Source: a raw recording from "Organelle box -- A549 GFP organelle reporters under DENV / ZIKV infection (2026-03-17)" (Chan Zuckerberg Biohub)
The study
Live A549 human lung adenocarcinoma cells, each well carrying one GFP-tagged organelle marker, were imaged in 3D every 6 h on a spinning-disk confocal in two uninfected wells, one Dengue-virus well and one Zika-virus well.

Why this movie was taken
It is one field of uninfected control well B5, part of a collection made to compare organelle reporters with and without infection; it was not chosen for what it shows. Left panel: GFP-tagged G3BP1, a marker for stress granules, as a maximum projection that may not span the whole cell depth, reduced in size, gamma 0.7, fixed contrast; the brightest parts can saturate. Right panel: label-free phase of the same field, one plane, reconstructed from brightfield. No nuclear or membrane channel is shown. Scale 0.353 µm per pixel. Only 5 frames, at 0, 6, 12, 18 and 24 h after the first; filming began a few hours after virus was added to the infected wells. Cells can move, divide or detach unseen between frames. Bleaching, drift and focus are uncorrected.

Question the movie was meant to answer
Without virus, how is the G3BP1 signal distributed in the cells, and do it, the cells' shape or their number change over 24 h?

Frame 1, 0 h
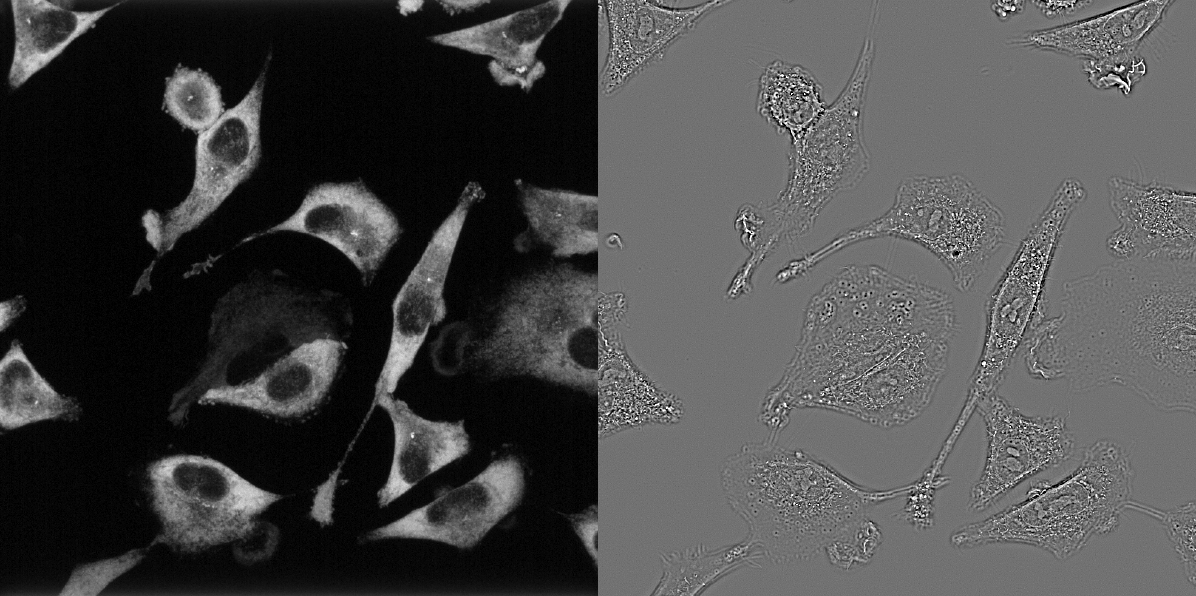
G3BP1 is spread through the cytosol of these A549 cells, as expected when translation is running normally. It is an RNA-binding protein. From other work, when stress blocks translation initiation, mRNAs released from ribosomes bind G3BP1 and condense with it into stress granules, typically many micrometre-sized droplets per cell within an hour. Dengue and Zika can interfere with this response, so these uninfected cells provide the baseline against which infected wells would be judged.

Here G3BP1 fills the cytoplasm right into the thin tails and is much weaker in the nuclei, and no cell shows the crowd of droplets that would signal a full stress response. Several cells carry one or a few small bright foci, often beside the nucleus. These could be small granules, aggregated reporter or material gathered near the centrosome or lysosomes; this marker alone cannot decide.

The cells are sparse and mostly well attached, many drawn out with a broad end and a long narrow tail, a shape suggesting migration. Two very broad cells look dimmer, probably because they are thin, express less reporter, or both. One rounded cell touching an elongated neighbour may be preparing to divide, newly divided or poorly attached; later frames may help tell.

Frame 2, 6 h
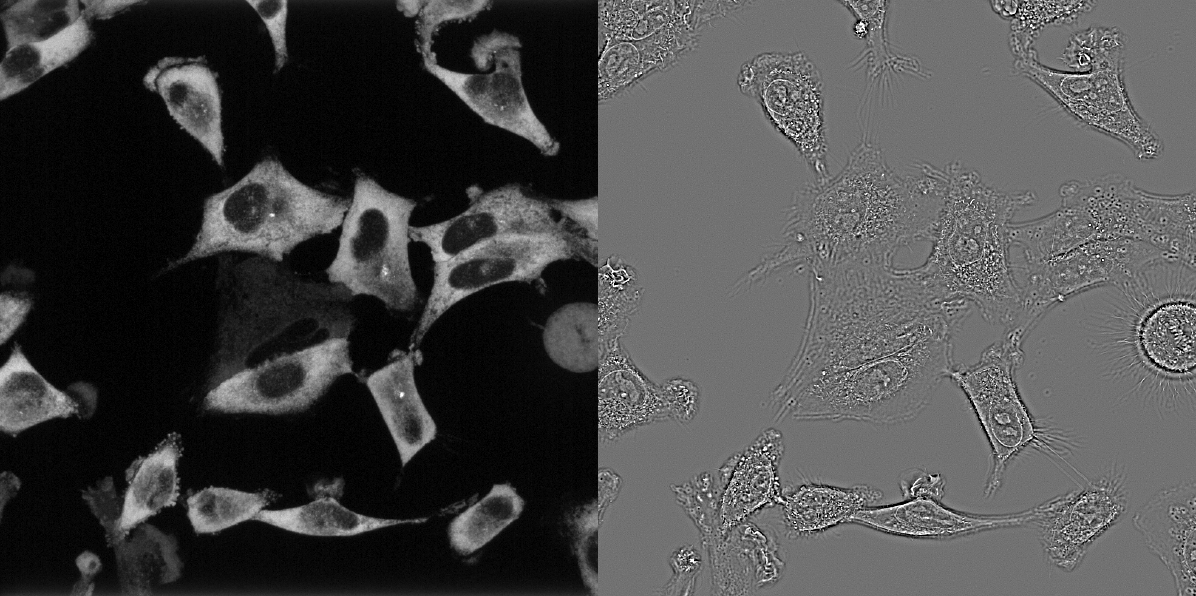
The A549 cells migrate and rearrange while G3BP1 stays spread through the cytosol, so there is still no sign of a widespread stress-granule response. Individual cells still show a compact bright focus or small cluster beside the nucleus. One or two perinuclear spots suit a local aggregate or centrosome-associated material better than a full stress response, though small granules remain possible.

Several central cells now touch, and long tails are less common there. With 6 h between frames, most individual paths are uncertain, including the fate of the earlier rounded cell.

Where one broad, dim cell lay, there is now a sphere about 23 µm across, ringed by retraction fibres, probably the same cell in mitosis. G3BP1 fills it without a dark round nucleus, as expected once the nuclear envelope breaks down. Phase shows a bar across the centre, and G3BP1 is excluded from a short bar at the same place, which together suggest a chromosome plate at metaphase. The sphere is about twice as bright as the broad cell was, so thinness explains part of the earlier dimness, yet it is still about half as bright as its flat neighbours. That could mean modest reporter expression, but dilution into the former nuclear volume, or a tall cell rising out of the imaged depth, would look the same.

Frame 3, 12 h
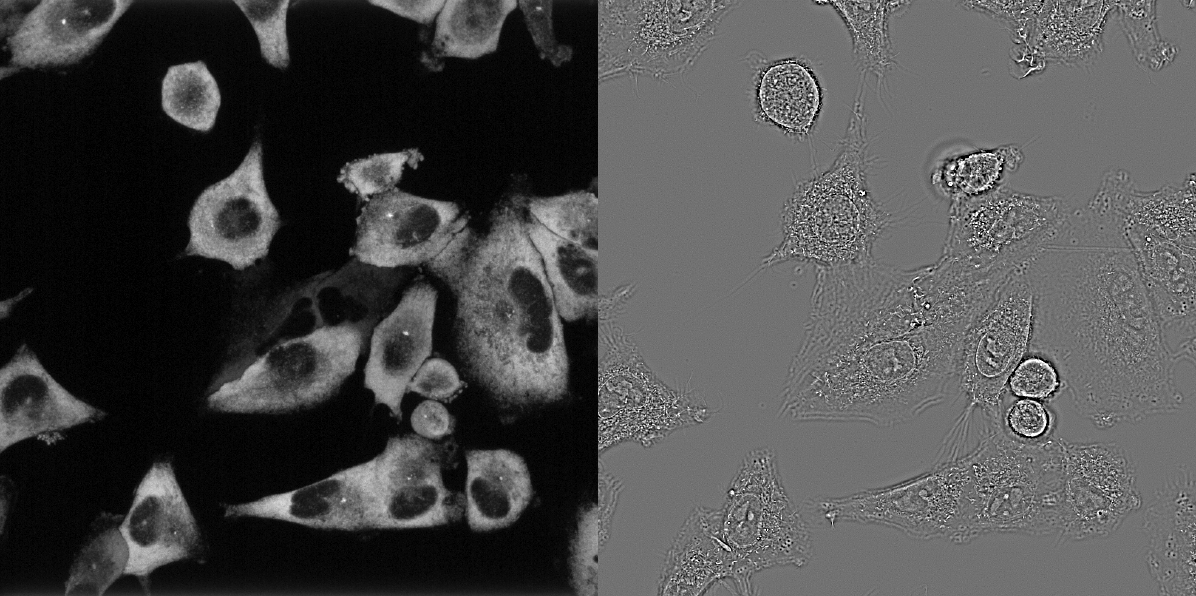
The unstressed state persists: G3BP1 still fills the cytosol of these A549 cells, and none shows widespread granules. Single foci remain beside many nuclei. In a large, flat cell with a long, curved nucleus, faint foci sit at the nuclear indentation, where centrosome and Golgi often lie. This favours local perinuclear material over stress granules, though the marker cannot prove it.

Cells continue to round and spread. The mitotic sphere is gone, and whether it completed division went unseen. The large flat cell near its former position could be that cell respread without dividing, one daughter, or a newcomer; brightness cannot settle this, because shape and thickness alter it. Two small, touching round cells, about 13–15 µm across, may be recent daughters of a smaller cell; together they hold only about half the volume estimated for the 6 h sphere, so they are unlikely to be its progeny. Only one shows a clear nucleus, so poorly attached cells remain possible. Where a pear-shaped cell stood at 6 h, there is now a rounded cell with an indistinct nucleus, perhaps entering mitosis. Another, compact and blebbed, could be dividing, detaching or dying.

The central dim cell stays dim beside bright neighbours, consistent with low reporter expression; its dark areas suggest a lobed or double nucleus.

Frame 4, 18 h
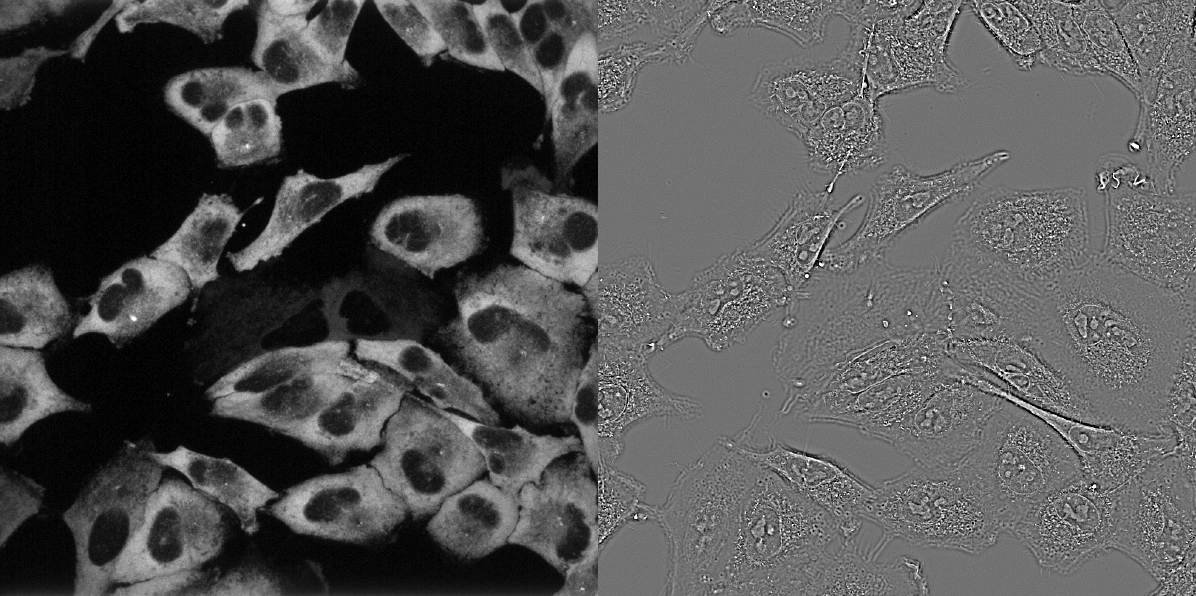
The unstressed A549 population becomes clearly more crowded, rising from about 25 to about 40 visible cells, including those cut by the field edge, while its cover of the field grows from roughly two fifths to three fifths. A549 cells elsewhere divide about every 21 h (PMC4964947), which would turn 25 cells into only about 30 in 6 h, so movement into view probably adds to division here unless many cells divided together. More cells now abut in small patches, as expected for an epithelial line filling free space. Below the dim central cell, a bright cell that had one nucleus at 12 h is replaced, within much the same tapered outline, by two closely apposed nuclei with a faint seam between them and a third nucleus alongside. A division is possible, but so is a neighbour squeezing in.

The obvious rounded cells are gone. A spread pair, each with two nuclear shadows, lies near the former large rounded cell and could be its daughters, though migration is equally possible. The two small round cells may likewise have respread, while the blebbed cell's fate is unknown.

G3BP1 remains diffuse and largely excluded from nuclei, with no field of granules, so crowding has not triggered a visible stress response. Isolated bright foci persist. The central cell stays dim beside brighter neighbours, supporting stable low reporter expression, and its two large dark areas now look more clearly separated, favouring two nuclei. Several other cells have paired or notched nuclei, so two dark areas alone do not prove recent division.

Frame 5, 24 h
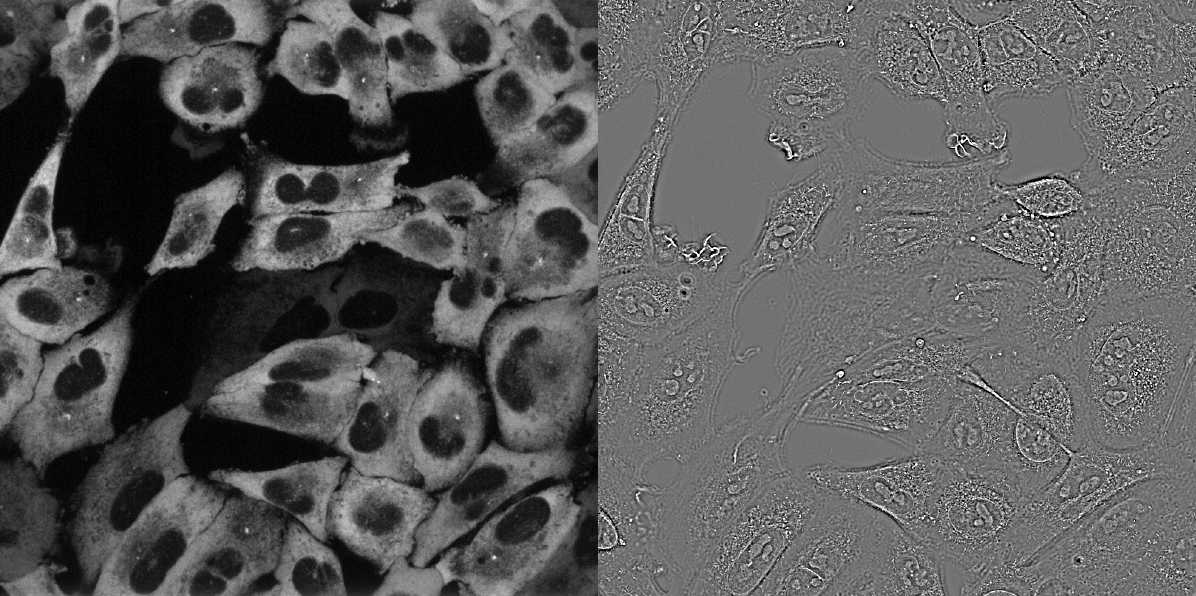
The A549 population keeps growing and closing its gaps, to roughly 45 visible cells from about twenty at the start, and now covers more than three quarters of the field. Over the whole day this is close to the slightly more than one doubling expected for A549 (about 21 h between divisions, PMC4964947), so division could supply most of the rise, with an unknown share from migration. The spindle-shaped cell near the centre probably became the blocky lower member of a closely apposed pair: both carry the same bright nuclear streak, perhaps cytoplasm in a nuclear fold.

Cells facing open space push out wrinkled membrane ruffles, clear in phase but faint for G3BP1, as expected where cytoplasm is thin. Two cells beside ruffles contain round vacuoles that exclude G3BP1, possibly macropinosomes formed as ruffles fold back.

The central dim cell remains dim, but a thin dark boundary, opening into a slit at one end, now runs between its nuclei, so two touching low-expressing cells fit better than one binucleate cell.

G3BP1 stays cytosolic with only isolated foci. At the sampled times, growth and crowding bring no widespread granule response, though transient granules could be missed.

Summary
G3BP1 is a cytosolic RNA-binding protein. From other work, it condenses with untranslated mRNAs into stress granules when translation initiation stalls. These uninfected A549 cells keep it diffuse and largely outside their interphase nuclei at every time point, with only isolated bright foci, so none shows a full stress response.

At 0 h the cells are sparse, and many have long tails suggesting migration. By 6 h they have rearranged, and one sphere ringed by retraction fibres is probably in metaphase: G3BP1 fills it without a round nuclear shadow but is excluded from a central bar, where phase shows a plate. At 12 h several other cells are round; some may be dividing or newly divided, while a blebbed one could be detaching or dying. By 18 h these have respread or left, cell number jumps, and contacting patches form. By 24 h the cells are crowded and mostly polygonal, with ruffles facing the remaining gaps. Division could supply most of the day's rise, but the 12–18 h jump is larger than steady division predicts, so inward migration probably contributes.

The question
The movie answers this partly. Distribution is clear: G3BP1 stays diffuse in the cytosol in all five frames, with a few foci in some cells and no widespread granules. The same kind of view does reveal granules when present: one Dengue and one Zika field of this experiment show many cells crowded with G3BP1 droplets by 24 h, whereas three other uninfected fields stay diffuse apart from one granule-bearing cell at 18 h in each of two fields from the same well (possibly the same cell). Brightness differs strongly between cells, but reporter level, thickness and bleaching prevent a firm statement about change in amount. Shape changes from sparse, often tailed cells (0 h) to more compact, contacting cells (18 and 24 h), with transient rounding at 6 and 12 h. Visible cells rise from about 20 to 25 (6 and 12 h), 40 and 45, and their cover from about a third to over three quarters of the field, but one field cannot give a division rate. Granules that formed and dissolved between frames would be missed.

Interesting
1. Many cells carry one or two G3BP1 foci beside the nucleus; in the large flat cell at 12 h they sit at the nuclear indentation. They could be centrosome- or lysosome-associated material, reporter aggregates or small granules. I moderately favour a non-stress origin. Co-stain pericentrin, LAMP1, TIA1 and poly(A) RNA, and test cycloheximide, which dissociates true stress granules by holding mRNAs on ribosomes (PMC4117795).

2. Several cells have paired, notched or crescent-shaped nuclear shadows, notably the large flat cell from 12 to 24 h. This could mean polyploidy, failed cytokinesis or a nucleus deformed by perinuclear organelles. The flat cell lies near where the 6 h mitotic sphere was, so an unfinished division is possible, but the link is unproven. DNA and membrane labels, with imaging every few minutes, would decide.

3. A dim cell keeps its place and its low signal from 0 to 24 h while others rearrange. It shows one nuclear shadow at 0 h, lobed at 6 h, then two, and by 24 h a thin boundary suggests two touching cells. The bright cell beside it had one nucleus until 12 h, but two apposed nuclei share its place from 18 h, so it divided or was joined. The dimness suggests stable low expression (fairly confident); the immobility could reflect strong adhesion (speculative). Test with clonal sorting, G3BP1 immunostaining, and frequent tracking with nuclear and paxillin labels.

